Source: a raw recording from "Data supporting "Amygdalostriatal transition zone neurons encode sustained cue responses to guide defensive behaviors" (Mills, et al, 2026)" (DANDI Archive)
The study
The authors ask how neurons of the amygdalostriatal transition zone (ASt), between the amygdala and the tail of the striatum, represent threat and reward cues and how this relates to defensive behaviour. Neurons expressing Drd1a or Drd2 were imaged in freely moving mice during a Pavlovian task or contextual fear conditioning.

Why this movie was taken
It is one recording of many, not chosen for what it shows. Male Drd1a-Cre mouse K029 is in the unconditioned (control) context on day 4 of contextual fear conditioning; another file shows this mouse in the conditioned context. A head-mounted one-photon Miniscope images a calcium indicator (not named) that brightens when a neuron is active. Left: fluorescence, mostly out-of-focus glow. Right: local change from each pixel's baseline (30th percentile of the clip), smoothed over space and 3 frames, diffuse background subtracted; active cells are bright spots, paired light and dark edges are residual motion. The authors motion-corrected the movie. Five raw frames are averaged per frame, about 0.33 s apart, for 59.57 s, starting 513 s into the recording. No stimuli are logged; behaviour is not shown. Scale not recorded; contrast is fixed within this movie.

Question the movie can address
Which spots, if any, change in brightness during this minute, when, and for how long?

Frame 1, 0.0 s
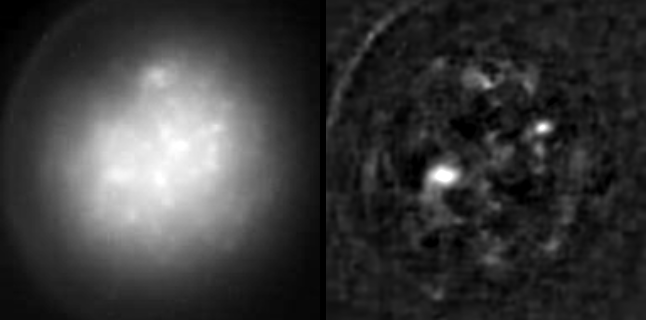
Drd1a-expressing neurons of the amygdalostriatal transition zone carry the calcium indicator, presumably through Cre-dependent expression. In other work, such striatal-type cells are mostly GABAergic projection neurons held well below threshold by potassium conductances, so they fire sparsely until convergent excitation, probably from cortex, thalamus and amygdala, depolarises them. Spikes then open voltage-gated calcium channels; the indicator brightens quickly and fades over roughly a second or more as calcium is extruded and buffered. Dopamine at D1 receptors generally makes such cells more responsive to strong input. With no logged stimuli and the mouse in the control context, this minute samples ongoing activity and cannot by itself link it to threat or behaviour.

At the start, most of the population sits near its baseline while two compact sources stand well above theirs: a strong, broader one on one side of the field and a smaller one on the opposite side. Each is probably an active neuron, though the broader one could merge neighbouring cells or processes. Both are already raised, so their onsets are unseen. Fainter patches nearby could be weak or out-of-focus activity, and the arc at the lens rim is residual motion. The broad raw glow mixes resting indicator, neuropil and deeper cells, so it does not measure activity.

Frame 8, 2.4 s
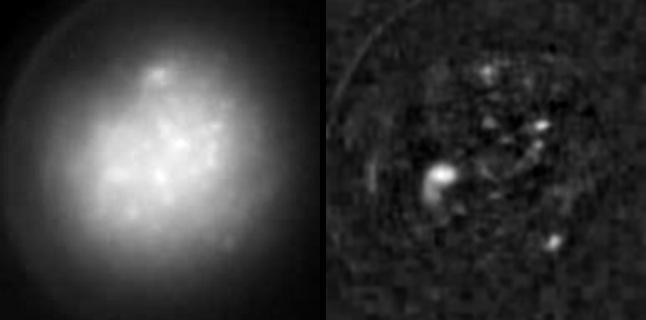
A third probable neuron becomes active near the lower edge of the population, while the two already-active sources stay raised. The newcomer climbs from a faint patch to a compact spot over about 2 s. That is slower than the calcium rise expected from one brief burst, even allowing for the three-frame smoothing, so spikes are probably accumulating as calcium enters faster than the cell clears it.

The strong source dims only slightly over 2.4 s. Calcium from a single spike would probably have fallen further, which suggests continued firing or slow clearance of a large load. A dimmer lobe beside it grows more distinct, supporting the earlier idea of a neighbouring cell or process, though light scattered from the strong cell is possible. The smaller source opposite weakens modestly.

Faint patches and dark areas elsewhere fade together, which fits tissue motion or background settling better than many neurons falling silent. The thin curved streak near the smaller source could likewise be motion at a vessel edge.

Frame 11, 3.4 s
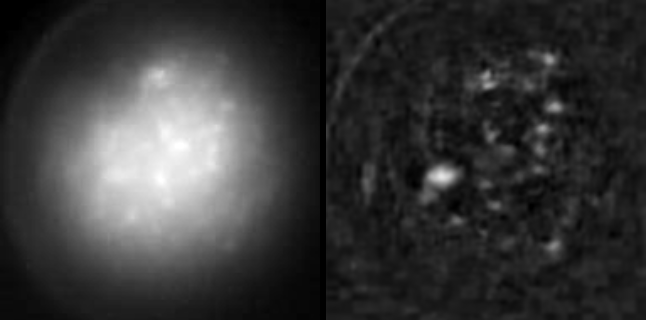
The third neuron's calcium signal is now falling, so its firing has probably eased and clearance is overtaking entry. Its spot near the lower edge of the population loses much of its contrast within about 1 s, although a slight tissue shift may exaggerate the drop. The smaller source opposite the strong one also weakens, as expected if few new spikes replace the calcium being cleared.

The strong source stays high, whereas its dimmer lobe fades and shortens. This unequal decline favours a separate cell or process over scattered light alone, but motion could also reshape the lobe.

Two compact spots strengthen along the smaller source's side of the population, the outermost first and the one nearer that source last. They could be neurons starting to fire in sequence. However, several structures shift slightly in the same direction while faint patches sharpen across the field, so resting-bright cells moving against their baseline remain a serious alternative. Persistence after the tissue settles would favour activity.

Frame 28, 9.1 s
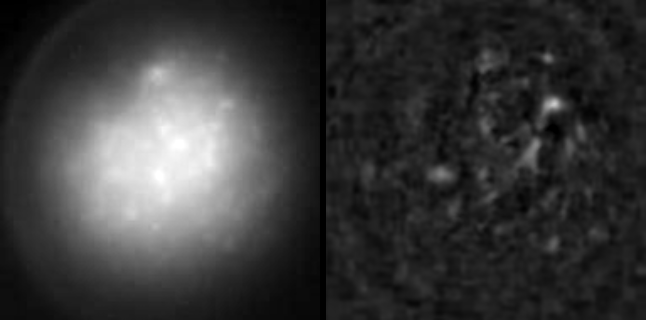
The inner of the two late-strengthening spots is very probably a firing neuron. Its calcium signal climbs over about 2 s to become the brightest in the population, peaks near 5 s, then falls without a pause to about half by 9.1 s; the flat-looking top until about 8 s is only the display reaching white. It holds its place while surrounding patches come and go, and it also brightens in the raw fluorescence, which weakens the motion explanation for this cell. The rise suggests a burst, and the steady fall needs only tapering spikes and slow clearance of a large load. The outer spot peaks near 4 s and still keeps roughly three quarters of its gain at 9.1 s, at a fixed site, so it is probably a second, weaker active neuron.

The original strong source halves over nearly 6 s, its lobe disappears, and the smaller source of the opening returns almost to baseline, as expected if firing eases and calcium is gradually cleared. These declines span the newcomer's rise, but a few cells cannot show that one inhibits another.

A dimmer neuron may be active just outward of the bright one from about 4.4 to 8 s. The brief speckling near 8 s and the later streak beside a dark patch fit tissue or vessel motion better.

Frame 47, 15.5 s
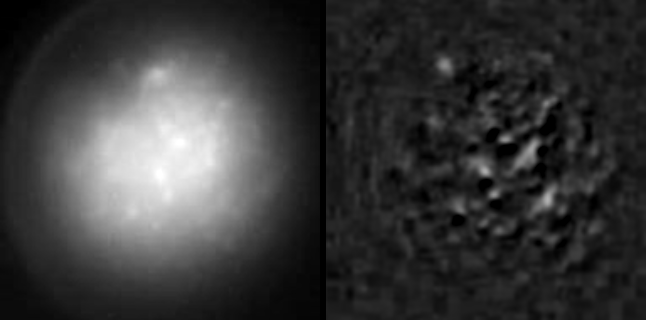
Activity passes to new cells as the earlier ones quieten. The neuron that dominated the last interval loses most of its calcium signal between 10 and 14.5 s, and the original strong source sinks almost to baseline. Both declines are slow, as if firing tapers off rather than stopping at once. The outer spot also fades.

Two probable neurons become active. One, between the bright neuron and the lower edge, rises between 12.1 and 13.5 s, suggesting a burst, and stays raised to 15.5 s, though somewhat weaker. It emerges while surrounding speckle is low, which favours activity over motion. The other, on the upper margin, appears by 14.5 s and strengthens over the next second. It lies outside the worst speckle, with no resting-bright cell at its position to shift.

The dark spots multiplying centrally mostly reflect tissue displacement, not inhibition, since several sit at or beside resting-bright cells. One, next to the fading bright neuron, is different: it covers the site of the smaller source that was active at the start. That cell is probably just quiet again, below a baseline raised by its own activity. The patch beside a resting-bright cell at 15.5 s and the nearly unchanging central wedge are doubtful as activity.

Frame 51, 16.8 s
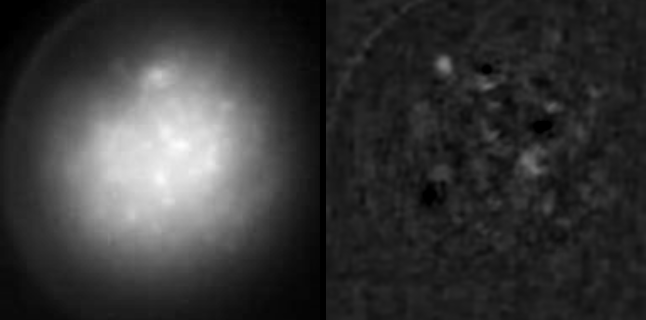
The neuron on the upper margin keeps its calcium high while the tissue around it settles. Its compact spot holds its place and its brightness through the collapse of the speckle between 15.8 and 16.5 s, strong evidence for activity. Having stayed raised for over 2 s since its appearance, it is either still spiking or clearing its calcium slowly.

The settling also tests the doubtful signals. The patch beside the resting-bright central cell disappears along with its dark partner, confirming displacement. The central wedge persists as a dimmer, rounder patch, but its shape and brightness change with the position of the tissue, so no active cell can be claimed there. The neuron toward the lower edge falls to a faint patch within about a second; it was probably active, but motion may exaggerate this last drop.

Two compact dark spots outlast the motion. One lies at the smaller source that was active at 0 s, the other at the lobe beside the original strong source. Both are probably neurons that have cleared their calcium: because each baseline is drawn from this same clip, a cell that is often active looks dark whenever it is silent. That is ordinary rest, not evidence of inhibition. The small dark spot near the upper edge pairs with a bright edge at a resting-bright cell and is at least partly residual motion.

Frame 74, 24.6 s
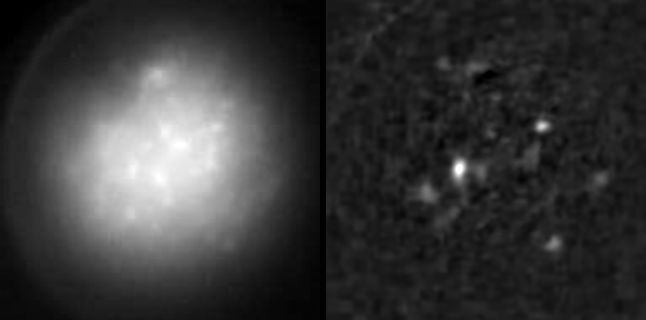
Firing moves through several neurons with overlapping calcium signals, and two of them had already been active at the start. An outer cell, new in this clip, rises to a peak by 18.2 s and fades over the next 6 s. The smaller source of the opening fires again: from darker than its surroundings at 16.8 s it becomes very bright between 18.2 and 19.5 s, suggesting a burst. This inner neuron holds its place through the motion near 21 s and declines from about 20 s, so spiking probably tapers off. On the opposite side, just inward of the original strong source, a third neuron appears by 23.2 s and reaches its peak near 24.3 s. The lower-margin neuron that fired at 2.4 s is active again, rising from about 20.5 s and staying raised to 24.6 s. The upper-margin neuron slowly returns toward baseline.

The dark spot at the strong source's old lobe stays steady until 23.2 s, then turns into a bright patch at the same site. The lobe is therefore probably a separate neuron that had been silent and is beginning to fire again. Renewed firing from the same few cells suggests that they share a high excitability or a persistent input, rather than activity spreading to ever new cells.

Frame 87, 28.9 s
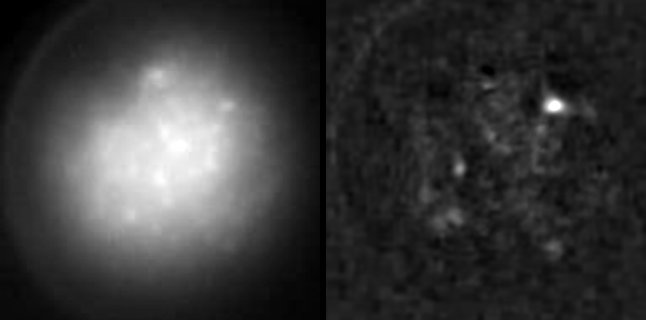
The neuron that dominated at 5 s fires strongly again, beside the inner neuron, whose own calcium is still clearing. It is a faint spot at 27.6 s, bright by 28.3 s and broader at 28.9 s, so its rise suggests another burst or quickly accumulating spikes. It is a separate cell from the inner neuron, not that cell displaced: both spots are visible at 27.6 s. It also stands out in the raw fluorescence and stays bright as the tissue settles. The short tail beside it could be a process or scattered light.

Across the population, the third neuron stopped climbing near 24.3 s and still holds about half of its peak at 28.9 s, consistent with tapering spikes and slow clearance. Just outward of it, the cell at the strong source's old lobe brightens to a peak near 25.2 s and then fades. The inner neuron falls to about a quarter of its peak, and the lower-margin source dims more slowly.

The branching strands between cells come and go with the speckle, so they reflect motion rather than active dendrites. A diffuse glow on the lower flank near 28.3 to 28.9 s is too broad to assign to a cell. The dominant neuron's second burst comes about 24 s after its first, so this population re-uses individual cells within a minute; the movie does not show what drives them.

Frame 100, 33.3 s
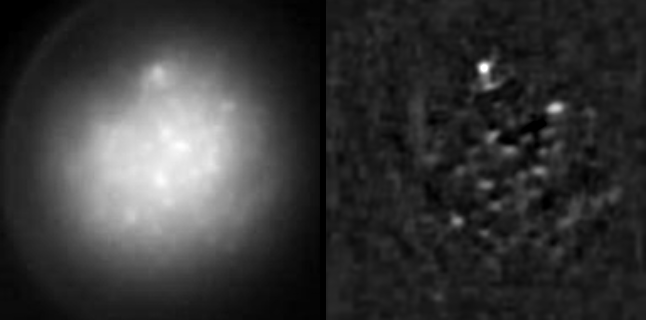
A neuron at the upper edge of the population starts firing while the previously dominant cell clears its calcium. The newcomer is faint at 32.0 s, compact and bright by 32.6 s, and stronger still at 33.3 s, so spikes are probably accumulating in a burst. It lies at a resting-bright cell, where motion could mimic activity. However, the surrounding speckle takes much the same pattern at 31.0 and 33.3 s, yet this site is dark at the first and bright at the second, so activity is much likelier. The earlier darkness may have been motion, or this cell resting below its own baseline.

The dominant neuron falls steadily from about 29 s, losing nearly half its signal by 33.3 s; its flat-looking top to about 31 s is the display reaching white. The inner neuron and the third neuron approach baseline. A weaker lower source rises between about 30.3 and 31.3 s and loses half its signal within about 1.3 s. This cell probably fired only briefly, and its quick fall shows that the indicator itself can dim in little more than a second. The slower tails elsewhere therefore probably reflect continued spikes or slow calcium clearance in those cells.

The central dark band weakens and returns with the speckle, so much of it is displacement, although its upper part lies at the now quiet inner neuron.

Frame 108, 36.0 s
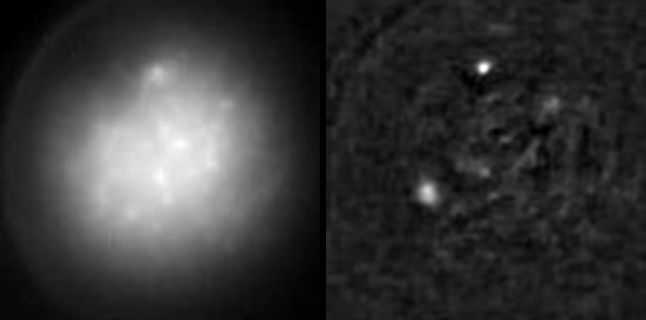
A neuron on the lower flank of the population fires while the upper-edge neuron stays strongly active. It is the cell that brightened at 25.2 s, at the strong source's old lobe, so this is renewed firing. It is not distinguishable at 33.7 s, appears faintly at 34.3 s, climbs to about 35.7 s and then levels off. This gradual rise suggests spikes accumulating faster than calcium is cleared, rather than one brief burst. Its spot holds its place and brightens while the surrounding speckle collapses, and no obvious resting-bright cell lies there to shift, so motion is an unlikely cause. Its broad outline could mean a cell slightly out of focus or closely packed neighbours.

The settling tissue also supports the upper-edge neuron: its compact signal survives, whereas the curved streak just below it vanishes and was probably displacement. The bright cell farther along that edge, the dominant neuron of 28.9 s, dims to a faint patch as the smooth continuation of its clearance. The central dark band shrinks to a small spot at the inner neuron, which is probably silent and below its own often-active baseline; nothing here requires inhibition. A faint central patch at 36.0 s remains uncertain beside a resting-bright cell.

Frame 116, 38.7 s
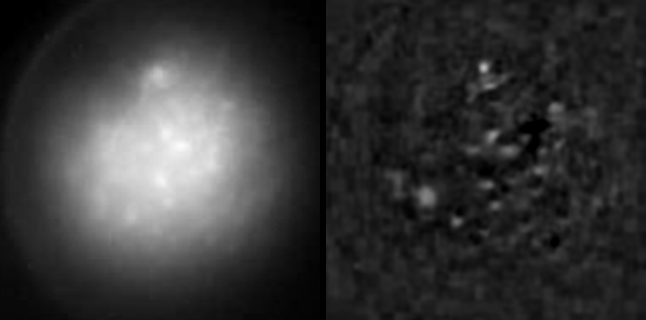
Both dominant neurons now clear calcium faster than it enters, so their firing has probably eased, and no new neuron convincingly takes over. The upper-edge neuron had passed its peak by about 34 s; its spot looks fully bright to 36.3 s only because the display reaches white. By 37.4 s it is near 60% of that peak, and it holds about there to 38.7 s, which suggests a few further spikes or slow clearance, with tissue motion adding uncertainty. The lower-flank neuron peaks near 36.3 s and loses about half its signal by 38.7 s, dropping most clearly between 37.0 and 38.4 s. Neither has reached baseline, so some spiking may continue.

The central spots that emerge from about 37.4 s are probably not a synchronous burst. They strengthen together, several sitting on the same side of resting-bright cells, as the curved streak and dark band also return: the pattern of shared displacement. Part of the dark band overlies the inner neuron, which is quiet. The patch beside the lower-flank neuron persists from 37.0 s but is too faint and diffuse to call active. The faint central patch at 36.0 s is gone by 37.0 s, so it remains unproven as activity.

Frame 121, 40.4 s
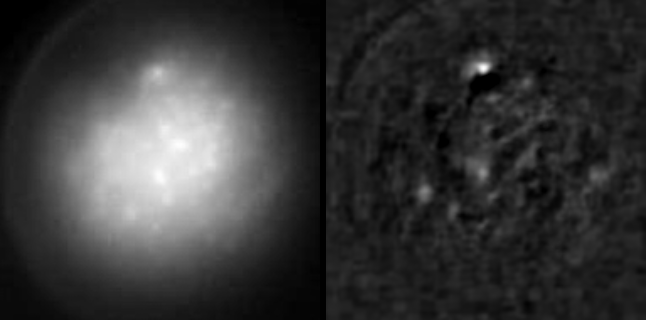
Tissue displacement changes direction here, and it accounts for the upper-edge neuron's apparent recovery. Its spot brightens from about 39.4 s, but a sharp dark partner forms directly beneath it by 40.0 s, this resting-bright cell sits slightly higher in the raw fluorescence, and the lens-rim arc returns. Followed at its shifted position, the cell's signal falls rather than rises, so it is probably still clearing calcium.

The central spots and dark band fade together by 40.0 s, which strengthens the view that they were displacement rather than a synchronous burst. The patch that forms next to a resting-bright central cell at 40.0 to 40.4 s is doubtful for the same reason.

The lower-flank neuron is smaller and dimmer than at its peak but changes little now, consistent with slow clearance or occasional spikes. On the opposite outer flank, a faint patch appears by 40.0 s and strengthens slightly. It lies at or close to the outer neuron that fired at 18 s and no resting-bright cell is there to shift, so that neuron is probably active again, more weakly. A small compact spot also emerges inward of the upper-edge cell by 40.4 s, possibly another neuron starting to fire.

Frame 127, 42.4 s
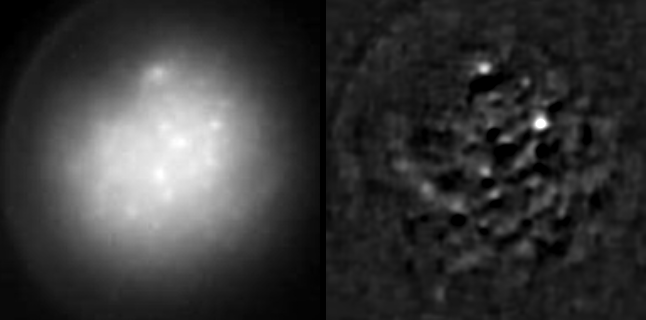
The inner neuron fires strongly again, on the flank below the upper-edge cell. This is the same site that was active at 0 s and at 19.5 s, so one cell has now fired at least three times in the clip. Its calcium signal is faint at 41.4 s, while the tissue is relatively quiet, then climbs to become the brightest in the population by 42.4 s. That rise within about 1 s suggests a burst with spikes still accumulating. It is already compact before the worst speckle, holds its place and stands out in the raw fluorescence, so displacement alone is unlikely, though it may add to the final brightness.

A smaller source between this neuron and the upper-edge cell strengthens by 40.7 s, peaks near 41.1 s, then weakens, probably after a few spikes. The upper-edge neuron stays bright even as its dark partner weakens near 41.4 s, so some calcium elevation probably underlies the motion.

The lower-flank neuron persists dimly, and the faint patch at the outer neuron stays weakly raised before fading slightly. The paired light and dark spots spreading centrally by 42.4 s fit renewed displacement, not synchronous firing or inhibition.

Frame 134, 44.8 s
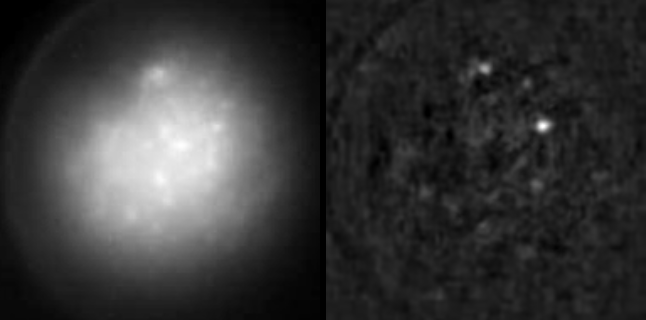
The inner neuron, on the flank below the upper-edge cell, still carries much calcium more than 2 s after its onset. Its signal passes its peak near 42.7 s and by 44.8 s has lost roughly a quarter, much as after its burst at 19.5 s, so its spiking has probably begun to ease while a large load clears slowly. Its compact spot survives as the speckle collapses between 44.1 and 44.8 s, which confirms activity.

The upper-edge neuron separates into two parts. Its brightening at 43.8 to 44.1 s accompanies a deeper dark partner, so displacement probably produced it. When that partner vanishes by 44.8 s, a weaker spot remains, supporting modest underlying calcium elevation. The smaller source between these two neurons also persists faintly, as does a compact patch below the bright neuron; both may be weakly active cells.

The central light and dark pairs nearly vanish, and the diagonal strand leaves only a trace, which argues against both a synchronous burst and widespread inhibition.

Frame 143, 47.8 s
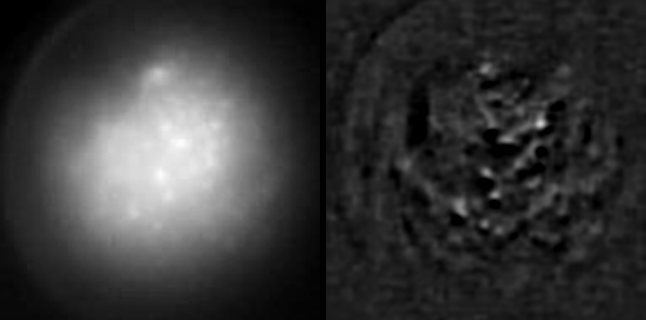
The inner neuron, on the flank below the upper-edge cell, goes on clearing its calcium, and no new neuron convincingly takes over. Its spot dims between about 45.1 and 45.8 s, while the tissue is quiet, so this is a real decline as spiking eases. It keeps falling at the same smooth rate, to about 40% of its peak by 47.8 s, over 5 s after onset. That long tail suggests tapering spikes or slow clearance. The smaller source above it fades to near background by 45.8 s, consistent with a few spikes at most.

The upper-edge neuron is weak and diffuse at 45.8 s, so little of its calcium elevation remains. Its brightening at 46.4 s comes with a dark partner beneath it and is weak evidence for renewed firing.

The resting-bright cells shift slightly toward the upper edge, and many gain dark lower flanks that deepen together to 47.8 s. The strands joining them, including one reaching the bright neuron, therefore probably reflect displacement, not active dendrites, and the dark areas do not show inhibition.

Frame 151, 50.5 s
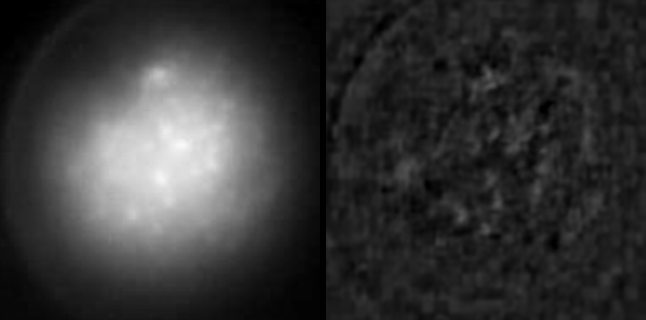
The Drd1a population is close to its resting level by 50.5 s, with no neuron clearly active. Bright and dark pairs across many resting-bright cells hold almost the same pattern until 49.5 s, then vanish together by 50.1 s. A shared loss within about 0.7 s is too fast and too uniform for many cells to clear calcium independently, so the tissue has almost certainly moved back toward its baseline position. The vanishing dark areas again argue against inhibition.

The inner neuron, on the flank below the upper-edge cell, loses the motion-sharpened edge of its spot in the same step, but its underlying signal steps down very little. It falls smoothly from about 40% of its peak at 47.8 s to about a fifth at 50.5 s, so the long calcium tail is real. It no longer stands out largely because the baseline of this often-active cell is itself raised.

Faint, grainy patches at the upper edge, the lower flank and the opposite outer flank could be weak activity or small remaining shifts. This lull fits the sparse firing expected of striatal-type cells, but sparse spikes could go undetected.

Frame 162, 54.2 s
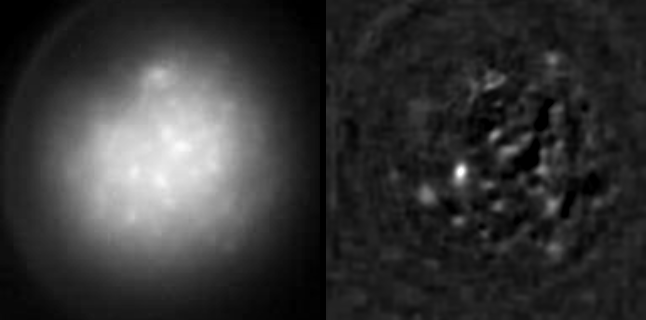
The lull ends as a neuron fires on the inner side of the population, across the central resting-bright cells from the recurring dark band. It is the third neuron of 24 s, firing again after about 30 s. At 52.8 s its site holds only a faint streak, but its calcium becomes compact and bright by 53.5 s and is the strongest in the population by 54.2 s. This rise over about 1.3 s suggests a burst, with spikes still accumulating. The surrounding speckle takes nearly the same pattern at 51.8 s without any bright spot here, and the cell now stands out in the raw fluorescence, so displacement is an unlikely cause.

Weaker sources join it by 54.2 s, all at sites active before: the lower-flank cell just outward, the outermost spot of 3.4 s beyond the upper-edge cell, and the lower-margin neuron, which begins slightly earlier. The cell that fired near 13 s, between the bright upper neurons and the lower edge, is also beginning to rise. Several neurons are thus starting to fire within about 1.5 s. Shared input is one possibility; coincidence is another.

The central light and dark pairs return, ease at 52.5 s and strengthen again together, as expected of repeated tissue displacement rather than firing or inhibition. Part of the dark band lies at the silent inner neuron.

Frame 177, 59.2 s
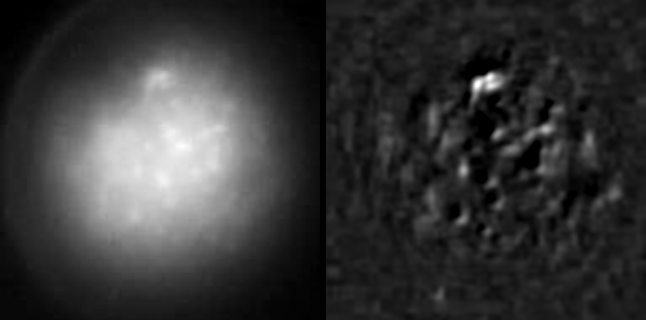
Firing spreads through more of the population before calcium clears. The inner-side neuron peaks near 54.5 s and falls to about half by 59.2 s, so its burst has probably ended and spiking tapers. As it peaks, the cell between the bright upper neurons and the lower edge reaches its own maximum near 54.9 s. Two adjacent neurons bordering the dark band then fire in turn: the nearer to the population's centre peaks near 56.2 s, and its outer neighbour climbs between about 55.2 and 56.5 s to become the strongest calcium signal. The neighbour is the inner neuron, firing again after its burst at 42 s. Both keep their gain when the tissue shift is allowed for, although a dark partner beside the outer one distorts its shape.

With the three weaker sources that persist as the speckle eases at 55.2 s, at least seven sources have risen within about 3 s, most of them in cells active earlier. In dorsal striatum, joint calcium activity is tightly associated with movement [PMC9643681]; shared input, perhaps during a movement, could explain this cluster, but behaviour is not shown and chance is not excluded. The weaker sources mostly fade from about 56 s.

The upper-edge cell's gain is probably displacement: its dark partner now lies above it, opposite to before, and deepens as it brightens. The late elongated patches fit the same motion, so the clip ends without a convincing new onset.

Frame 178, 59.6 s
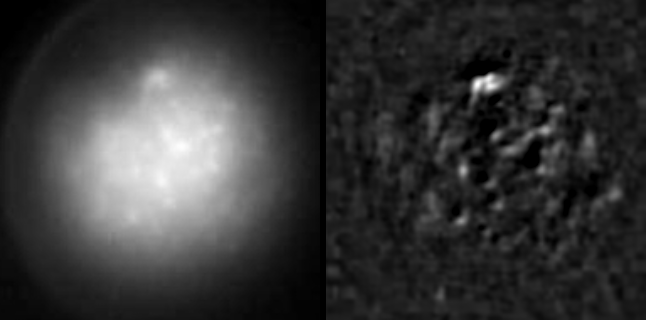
No Drd1a neuron visibly starts or stops firing in the last third of a second. The compact spot on the inner side of the population and the weak outer patches hold nearly steady. The smoothing shares data between these neighbouring frames, so this steadiness cannot separate continued spiking from slow calcium clearance.

The upper-edge cell stays bright beneath its dark partner, but in the raw fluorescence its outline changes from broad and hooked to more compact as nearby resting-bright cells shift slightly. A neuron's shape would not change that fast, so displacement still explains most of its signal. Several lower light and dark pairs weaken slightly together, which also fits motion rather than firing or inhibition.

Over the minute, a limited set of neurons raised their calcium for seconds, and about half of them did so more than once. Most events came singly or with a few overlapping tails, except for the cluster of onsets at about 53 to 56 s that followed the lull near 50 s. That fits sparse but recurrent activity, with at least one moment of possibly shared drive; without logged behaviour its cause remains unknown.

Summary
Drd1a-expressing striatal-type neurons generally stay silent until convergent input depolarises them; in the ASt such cells receive strong auditory-thalamic excitation [PMC13684785]. Spikes then admit calcium faster than the cell clears it, so the indicator rises quickly and fades slowly. Here a limited set of cells fired, several repeatedly. The strong source at 0 s only decayed. The smaller source of the opening, an inner neuron, fired again at 18-19.5 s, 41-42.5 s and 55-56.5 s. Its bright neighbour fired at 3-5 s and 27-29 s, and the inner-side neuron at 22-24 s and 53-54 s. The lower-flank cell, seen first as the strong source's lobe, fired at 23-25 s, 34-36 s and 54 s. Others rose once strongly: the upper-margin neuron by 14.5 s, an outer neuron at 17-18 s and the upper-edge neuron at 31-33.5 s. After a lull near 50 s, at least seven sources rose within about 3 s. Repeated tissue displacement produced most central light-dark pairs, which show neither synchronous firing nor inhibition.

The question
The movie answers it largely. About fourteen sites change through probable neuronal activity, and seven of them do so more than once. Most rise over roughly 1-2 s. The brightest then fall to half in about 4-6 s; weaker or briefer events halve in 1.3-3 s or, in a few cells, more slowly than 6 s. Flat tops are mostly the display reaching white, not sustained plateaus. The clearest frames have little motion: 16.8 s, 20.2 s and 36.0 s. The onsets of the two sources at 0 s are unseen. The upper-edge signal after 39 s is strongly affected by displacement, and its brightness at 59.6 s is mostly motion. Weak sources, the central wedge and exact offsets remain uncertain. The cause of activity cannot be addressed.

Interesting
1. The same cells fire again and again. Return events fall on the earlier site to within a small fraction of a spot, and compact dark spots, as at 16.8 s, are largely these cells at rest, because a frequently active cell raises its own baseline. Confidence is high for recurrence, moderate for the dark spots. The same field is recognisable in this mouse's conditioned-context recording, where at least four of these sites are also active. Test: follow each cell across both whole recordings and ask whether its event rate changes with context.

2. Calcium outlasts a brief burst in most bright cells, yet one weak lower source halves in 1.3 s, so the indicator alone does not set the long tails. A single striatal up state is unlikely to explain them: under anaesthesia these last only about 0.4 s [PMC5869016]. Repeated up states, tapering spikes or slow clearance of a large load remain possible. Confidence is moderate that the tails are cellular, low about which mechanism. Test: simultaneous electrophysiology.

3. The cluster at 53-56 s involves about half of the active sites. Randomly shifting each cell's onsets reproduced so large a cluster in roughly 0.2-10% of trials, depending on which sources were counted, so shared drive is suggested, not established. Movement is one candidate, since joint striatal activity accompanies it elsewhere [PMC9643681]. Test: repeat over the whole recording and align the clusters to behaviour in both contexts.

